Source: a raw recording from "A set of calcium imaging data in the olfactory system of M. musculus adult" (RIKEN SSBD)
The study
A collection of in vivo two-photon GCaMP recordings from the adult mouse olfactory system (sensory neuron cell bodies, their axon terminals in glomeruli, and mitral/tufted cells), made to compare activity during nasal airflow and during odors at several dilutions.

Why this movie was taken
It is one recording of many, from a valeraldehyde 1:100 series (odor and dilution inferred from the file label), in a living, tracheotomized mouse with artificial sniffing, one cycle per 0.6 s (inferred). GCaMP3 (brighter when calcium rises) is imaged in mitral/tufted cells, probably their dendrites in glomeruli (inferred). Both panels show the same 461 x 24 µm strip, 0.66 µm per pixel. Top: fluorescence in gray. Bottom: dF/F against the mean of 48-53 s, blurred: black no change, red +30%, yellow +80%, white +150% or more, blue -25%, cyan -50%. The 271 frames, 0.103 s apart, each average 3 scans and cover 48.0-75.9 s of an 81 s recording. Exposure lasts 12 s; its onset, about 55 s, is inferred from other trials, not recorded. There is no breathing trace and no correction for motion or bleaching, and the detector offset is not subtracted.

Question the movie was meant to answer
Does calcium in this strip change around the odor period, and if so where, when and in which direction?

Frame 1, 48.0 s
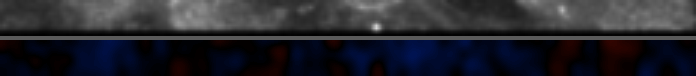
Mitral and tufted cells are the olfactory bulb's output neurons. Each typically sends one apical dendrite into a glomerulus, where axons of sensory neurons sharing one odorant receptor release glutamate onto it. Periglomerular and other local interneurons inhibit these dendrites and the sensory terminals, so an odor can raise calcium in some glomeruli and lower it in others. Other work shows that many sensory neurons also respond to airflow pressure, so artificial sniffing alone may drive the circuit at each 0.6 s cycle. Valeraldehyde, an aliphatic aldehyde known to recruit dorsal glomeruli, will test how odor input adds to, or suppresses, that ongoing drive.

For now the dendrites are in their pre-odor state. Resting GCaMP3 fluorescence is uneven: broad brighter zones, tens of micrometres wide, are probably dendritic tufts in glomeruli cut by this narrow strip, with dimmer neuropil or vessels between them. A compact spot a few micrometres across could be a dendrite in cross-section or a small, brightly labelled process. Calcium sits close to its baseline, with only weak, patchy deviations in both directions and no zone strongly active. One frame cannot separate sniff-linked fluctuation from noise or slight tissue movement.

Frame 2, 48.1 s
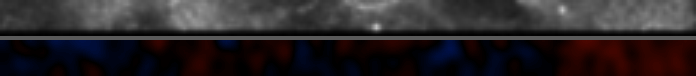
The tufts remain in their pre-odor state, but their calcium may be fluctuating together within a glomerulus. The clearest change is in the zone at one end of the strip, where a patchy, weak elevation becomes a nearly continuous rise over about 90 µm, still well below +30%. That is roughly glomerular width, and the zone partly coincides with bright resting neuropil. Elsewhere, much of the slight deficit returns toward baseline, leaving a weak mosaic of both signs.

Apical tufts in one glomerulus share sensory input and are coupled electrically and by glutamate spillover, so they tend to rise together. One airflow-driven volley could therefore produce such a broad, shallow increase, and 0.1 s is enough for GCaMP3 to begin brightening. This is a guess: noise or a small focus shift could do the same, and the compact spot near the strip's edge dims slightly. Recurrence every six frames or so would favor sniff coupling.

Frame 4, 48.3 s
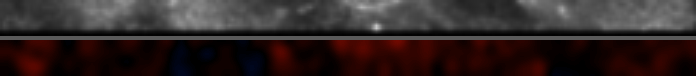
The weak calcium rise is no longer confined to one end of the strip. Over 0.2 s it spreads to the tufts and neuropil through most of the strip, with the middle now most consistently elevated, while the end that rose first fades to a patchier signal. This weakens my earlier single-glomerulus reading: the fluctuation spans several probable glomeruli. It averages only a few percent, and part of one bright resting zone remains at or slightly below baseline, so the tissue is not brightening uniformly.

A shared airflow volley could do this, because many sensory neurons are pressure-sensitive and would excite many glomeruli within one sniff. Other work shows that mitral and tufted cells fire at different sniff phases, which could stagger the rises, but an order read from two or three noisy frames is only a guess. The compact processes keep their shape and position within noise, so the tissue shows no sideways shift that would explain the rise; a small change of focus remains possible. Odor is not expected yet, making this baseline variability.

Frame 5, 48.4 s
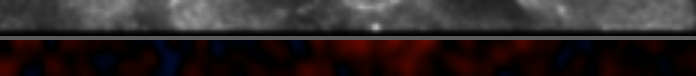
The tufts remain at rest, and the widespread weak rise is breaking up. Only the middle of the strip, near the compact bright process, keeps a fairly continuous elevation for a second frame, still below about +30%. Toward both ends the neuropil returns to a patchwork around baseline, with small dips appearing where calcium looked slightly raised 0.1 s ago.

The two behaviors probably differ in origin. GCaMP3 releases calcium slowly, with fluorescence typically decaying over several hundred milliseconds, so patches that vanish or reverse within 0.1 s are more likely photon noise or slight tissue movement than dendrites clearing calcium. The middle zone's persistence fits indicator kinetics better and could be the tail of a small airflow-driven or spontaneous input, though two frames cannot establish that. This weakens my earlier suggestion that different glomeruli rose in sequence: much of that apparent order may have been flicker.

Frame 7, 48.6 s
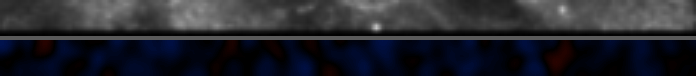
The dendrites are still in their pre-odor state, and the weak calcium elevation is gone from nearly the whole strip. The middle stays slightly raised for another 0.1 s while the ends dip, then almost all of the neuropil falls just below its mean, by only a few percent. The baseline is an average over several sniffs, so a small deficit need not mean inhibition; it could be the trough of a rhythm.

Slight deficit, broad rise and deficit again span about 0.6 s, which fits one artificial sniff, but a single cycle proves nothing. A loss this fast and widespread, reaching dim regions as well as probable tufts, also fits a small focus shift from heartbeat or the animal's own breathing. The compact processes hold their position and vary in shape only as much as noise allows, so they give no support for sideways movement. The middle zone's quick reversal weakens my reading of it as a slow GCaMP3 tail.

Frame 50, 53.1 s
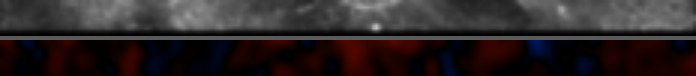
The dendrites are still in their pre-odor state after several airflow cycles: resting fluorescence keeps the same pattern of probable tufts and dimmer gaps, and calcium shows no sustained shift. What has become clearer is a weak rhythm in the middle of the strip. There the signal is raised at about 52.4-52.5 s, falls slightly below baseline by 52.9 s and is raised again now, still below about +30%. Toward the ends, the neuropil follows it less consistently.

This return after 0.6-0.7 s is the recurrence I was looking for, and strengthens the case for sniff-coupled input, probably sensory axons driven by airflow in some glomeruli more than others. The fall takes a few tenths of a second, plausible for a small GCaMP3 transient. Movement remains possible, because dim tissue dips too and the arc near the compact spot brightens with the rise; the spot's stable position argues against a large sideways shift, but not a focus change. Odor responses must exceed this ripple.

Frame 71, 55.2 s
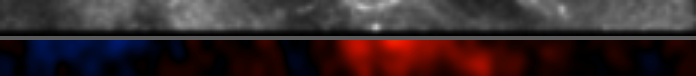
A group of mitral/tufted dendrites in the middle of the strip has probably just received its first odor-driven excitation. Calcium there jumps from near baseline to about +30% within 0.1 s, clearly above the earlier ripple, across roughly 120 µm beside and beyond the compact spot. That is about one glomerulus or parts of two neighbors. Sensory axons carrying a valeraldehyde-sensitive receptor would release glutamate onto these tufts, and calcium would enter through synaptic and voltage-gated channels. The timing fits the inferred onset, but one frame cannot prove it.

The same middle region had risen weakly at 54.8-54.9 s and returned to baseline by 55.1 s, which continues the 0.6 s rhythm. The new rise comes sooner than that rhythm predicts. The brightest resting tufts stay near baseline and structures keep their positions, arguing against movement. A slight deficit at one end was already present at 55.1 s, so inhibition triggered by this rise does not explain its start.

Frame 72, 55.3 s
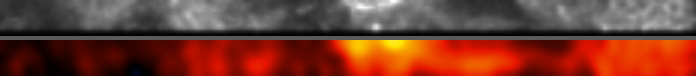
The odor-driven excitation is now strong and involves several groups of mitral/tufted dendrites. The middle tufts climb from about +30% to roughly +70-80% beside the bright arc, far above the sniff ripple. At the end beyond them, a region at least 75 µm wide goes from baseline to about +40% within 0.1 s, revealing a fine mesh of probable dendrites around dark gaps. The bright resting tufts on the other side of the middle, quiet a frame ago, also rise, to about +20-30%.

The band between the middle and the newly active end stays much weaker, so this looks less like a wave spreading through neuropil than parallel sensory input to separate glomeruli. Valeraldehyde probably activates several receptor types. The middle's lead of about one frame may reflect stronger or more sensitive input, or earlier detection of a larger signal. The slight deficit at the opposite, quietest end has reversed to a weak rise, so it was probably baseline fluctuation rather than odor-evoked inhibition.

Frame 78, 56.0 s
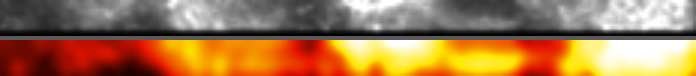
The dendrite groups now follow different time courses. All three climb steeply until about 55.5 s. The tufts at the strip's far end overtake the middle by then, which weakens my idea that the middle led because its input was stronger. After a brief plateau, with a slight sag in the middle, the middle and far-end groups rise again at 55.9-56.0 s, parts reaching about +150%. The bright tufts on the other side of the middle instead fall from about +80-90% to +50-60%.

The second rise comes 0.6-0.7 s after the first, as expected if the next sniff delivers fresh odor and its calcium adds to GCaMP3's slow tail. The declining tufts may receive weaker or adapting input, or more inhibition from periglomerular cells. They also started later, so their second rise may simply be pending. Narrow bands between the groups stay far weaker, supporting separate glomerular units. The quietest end rises modestly, then partly falls back; no region shows clear suppression.

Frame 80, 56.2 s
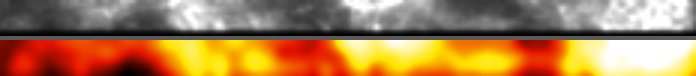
The bright tufts on the near side of the middle now take their own second step of excitation, about 0.1-0.2 s behind the middle and far-end groups. Their calcium climbs from about +50-60% to +80% or slightly more, most clearly in the brightest resting neuropil and in small foci beside it. Their earlier fall was therefore probably just the gap between two sniff-driven inputs, so adaptation or stronger inhibition is no longer needed to explain it. Having lagged on both rises, these dendrites may receive later sensory input, perhaps from receptors less sensitive to valeraldehyde.

The middle tufts hold near their peak, as expected if GCaMP3 decays slowly; the far end may still be rising, but much of it is beyond the +150% display limit. The quietest end also rises in patches, to about +30-40%, which could be weak input or out-of-focus light from active neighbors. A pocket beside it stays near baseline, arguing against uniform brightening.

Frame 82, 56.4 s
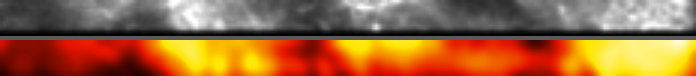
The mitral/tufted dendrites are entering the gap between two sniffs, and calcium falls in most groups without nearing baseline. The far end drops from beyond +150% to roughly +110%, so it was at or past its peak by 56.2 s rather than still climbing. The middle eases to about +80-90% beside the arc, and its weaker flank falls further, to about +50%. Losing roughly a quarter of the signal in 0.2 s is plausible for GCaMP3 unbinding calcium as dendrites pump it out once sensory drive pauses; feedback inhibition from periglomerular cells could add to this but is not needed.

The bright tufts on the near side barely decline, staying near +90%, so their lag now extends to the falling phase, consistent with later input. The quietest end slips to about +15-20% while these neighboring tufts hold, which weakens my idea that it merely collected their out-of-focus light; weak sniff-linked input or slight movement fits better.

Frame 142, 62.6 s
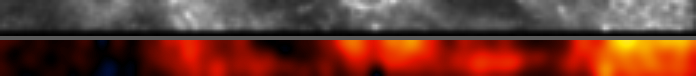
After about 7 s of probable odor exposure, the mitral/tufted dendrites are still excited but have adapted, and each sniff now adds a smaller pulse to a lower plateau. Within one cycle, calcium at the far end swings between about +40% and +85%, having passed +150% early on. The middle swings between roughly +20% and +50% in its brighter parts, and the near-side bright tufts between about +25% and +60%. In other work on prolonged odor, such a decline came mainly from adapting sensory neurons (PMC4585128), which would release less glutamate; GABA acting on their terminals and on the tufts may cut it further, and falling odor delivery is also possible.

The lag survives adaptation: now the middle and far end are already rising again while the near-side tufts are still falling. That supports a stable difference in input timing between glomeruli. The quietest end keeps only a remnant of its response, a few percent that still waxes and wanes with the sniffs. A few small dips there and at the compact spot could be mild inhibition, but the tissue has slid a fraction of a micrometre sideways since baseline, enough to dim the edge of a small bright structure. Bleaching cannot explain the much larger losses in the active tufts.

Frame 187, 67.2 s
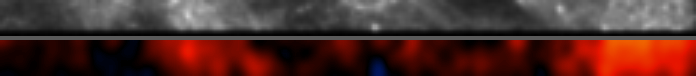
After roughly 12 s of probable odor exposure, the mitral/tufted dendrites still fire a calcium pulse with each sniff, and adaptation has leveled off. The far-end peaks, averaged over the group, bottomed out near +57% at 63.3 s and recovered to about +70-80% by 66 s, so its drive is not simply running down. The middle tufts have changed little: they peak near +25-35% and fall to about +10% between pulses, while the far end falls only to about +30-40%. Its input is probably stronger or longer within each sniff, leaving calcium and GCaMP3 too little time to recover. The near-side bright tufts, at about +15-35%, still lag the far end by roughly 0.1 s and the middle by 0.15 s. Such fixed lags fit other work, in which glutamate reaches different glomeruli at different, reproducible times after inhalation (PMC8059884).

The current low is close to the trough one cycle earlier, so it does not show odor ending, although that is due about now. The compact spot and a patch toward the quietest end sit slightly below baseline; the spot dips most in the troughs. Weak inhibition or bleaching could explain this, as could a slow sideways slip of about 0.4 µm.

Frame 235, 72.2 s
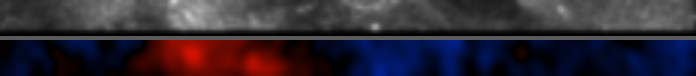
Odor drive has probably ended, and one glomerular group answers its removal with renewed excitation. The far-end dendrites miss their next pulse and collapse within 67.2-67.8 s. As they do, the near-side bright tufts climb from about +12% to +35-40% at 68.4-69.1 s, slightly above their last odor pulses, in two foci nearly 50 µm apart. They fade to pulses of about +15% by 72.2 s, with the foci a little higher. A rise after odor drive stops cannot be GCaMP3's slow tail, so this is an OFF response. Its pulses also fall about 0.2 s later in the sniff than during odor, almost in antiphase, so the drive has changed in timing as well as size.

Release from inhibition by the now-silent glomeruli could cause this. So could falling odor: in other work nearly half of mitral/tufted glomeruli respond less at high concentrations than at lower ones (PMC11908152), so a sensitive receptor detecting residual valeraldehyde might drive its tufts harder during washout.

The middle tufts drop below baseline by 67.6 s and stay about 5-10% low, with a sniff ripple roughly half its pre-odor size. Airflow input therefore persists. A deficit starting as excitation ends fits adapted sensory neurons or lingering inhibition better than gradual bleaching.

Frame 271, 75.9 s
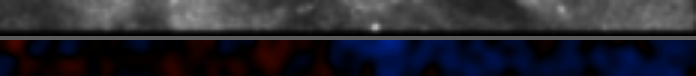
The near-side bright tufts have now lost their OFF excitation, so all the dendrite groups have left the odor-driven state. Their pulses shrank from about +15% at 72.1 s to +11% at 73.3 s and +5% at 74.5 s, and through the latest sniff cycle they stay within a few percent of baseline. So gradual a fade fits residual valeraldehyde clearing, adapted sensory neurons recovering, or inhibition returning to its resting level, and does not separate them.

The middle tufts still sit about 4-10% below baseline, rising and falling with each sniff by about 2% either way, roughly half their pre-odor ripple. Airflow therefore still reaches them, but more weakly or against more inhibition. The far end is about 5-6% low, while the quietest end and the nearer band stay close to baseline and structures have not shifted sideways further. A deficit largely confined to tufts that odor had excited favors a physiological after-effect, although a slight focus change or activity-independent bleaching cannot be fully excluded.

Overall, calcium rose in three probable glomerular groups at about 55 s and pulsed with sniffs while adapting. At odor's end two groups fell silent and below baseline while the third was re-excited for several seconds. No clear suppression accompanied the odor; the late deficit's cause remains uncertain.

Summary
Mitral and tufted dendrites collect glutamate from sensory axons in glomeruli, each served by one receptor type, while local inhibition shapes the result. Before odor (48.0-55.1 s), calcium in this strip stayed near baseline. A weak ripple, strongest in the middle (about 4% either way), recurred every 0.60 s and was probably airflow-driven. At 55.2-55.3 s three probable glomerular groups became excited: the middle, the far end and, slightly later, the near-side bright tufts. Calcium stepped up again about one sniff later, with the far end passing +150% near 56.0-56.2 s. By 62.6 s each sniff added a smaller pulse to a lower plateau, which fits adapting sensory input, inhibition or falling odor delivery; far-end pulses then partly recovered. The kymograph, sampled in the far-end group, shows this drive collapsing at about 67.3 s, roughly 12 s after onset, with a faint tail to about 69 s and a slight deficit after 70 s. As it collapsed, the near-side tufts gave an OFF response, climbing from about +12% at 67.3 s to +35-40% at 68.4-69.1 s. They still pulsed at 72.2 s and were near baseline by 75.9 s.

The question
Calcium changes clearly around the odor period, and the main direction is up. The rise starts at 55.2 s in the middle and at 55.3 s in the far-end and near-side groups, while the quietest end and the bands between groups respond weakly. A second rise, confined to the near-side tufts, follows odor's end. The 55.3, 56.0, 62.6 and 68.5 s frames show this best, against 48.0 and 48.6 s. The far-end kymograph confirms an abrupt start and end about 12 s apart, matching the stated exposure, and three repeat trials show the same onset, end and OFF response. No convincing suppression appears during odor. After it, the middle falls below baseline by 67.6 s and stays 5-10% low, and the far end drifts to about 5% low. This fits inhibition or adaptation better than bleaching, because it begins as excitation ends and spares the quiet end in this trial, but focus change is not fully excluded. Without recorded valve timing or a blank, the movie cannot prove valeraldehyde was the cause.

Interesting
1. The near-side tufts lag by 0.1-0.2 s at onset, and within later sniffs by about 0.1 s behind the far end and 0.15 s behind the middle. The lag recurs in three repeat trials, so I am confident in it, less in its cause; their receptors may be driven later in each sniff. Faster scanning with a breathing trace, across several dilutions, would test it.

2. These same tufts are re-excited when odor ends, pulsing about 0.2 s later in the sniff than during odor. I am confident in this OFF response, which is larger in the repeat trials, but not in its cause. Release from inhibition by neighboring glomeruli could explain it, as could a sensitive receptor whose output grows as concentration falls. Recording odor concentration at the nose, imaging sensory terminals and blocking GABA receptors would separate these.

3. The middle tufts settle below baseline after odor while keeping a sniff ripple about half its earlier size. During odor their pulses also peak about 0.08 s earlier in the cycle than the airflow ripple did, so odor may shift timing as well as strength. Confidence in the changes is moderate, in their cause low. Blank trials with a calcium-insensitive reference dye would expose bleaching and focus change.

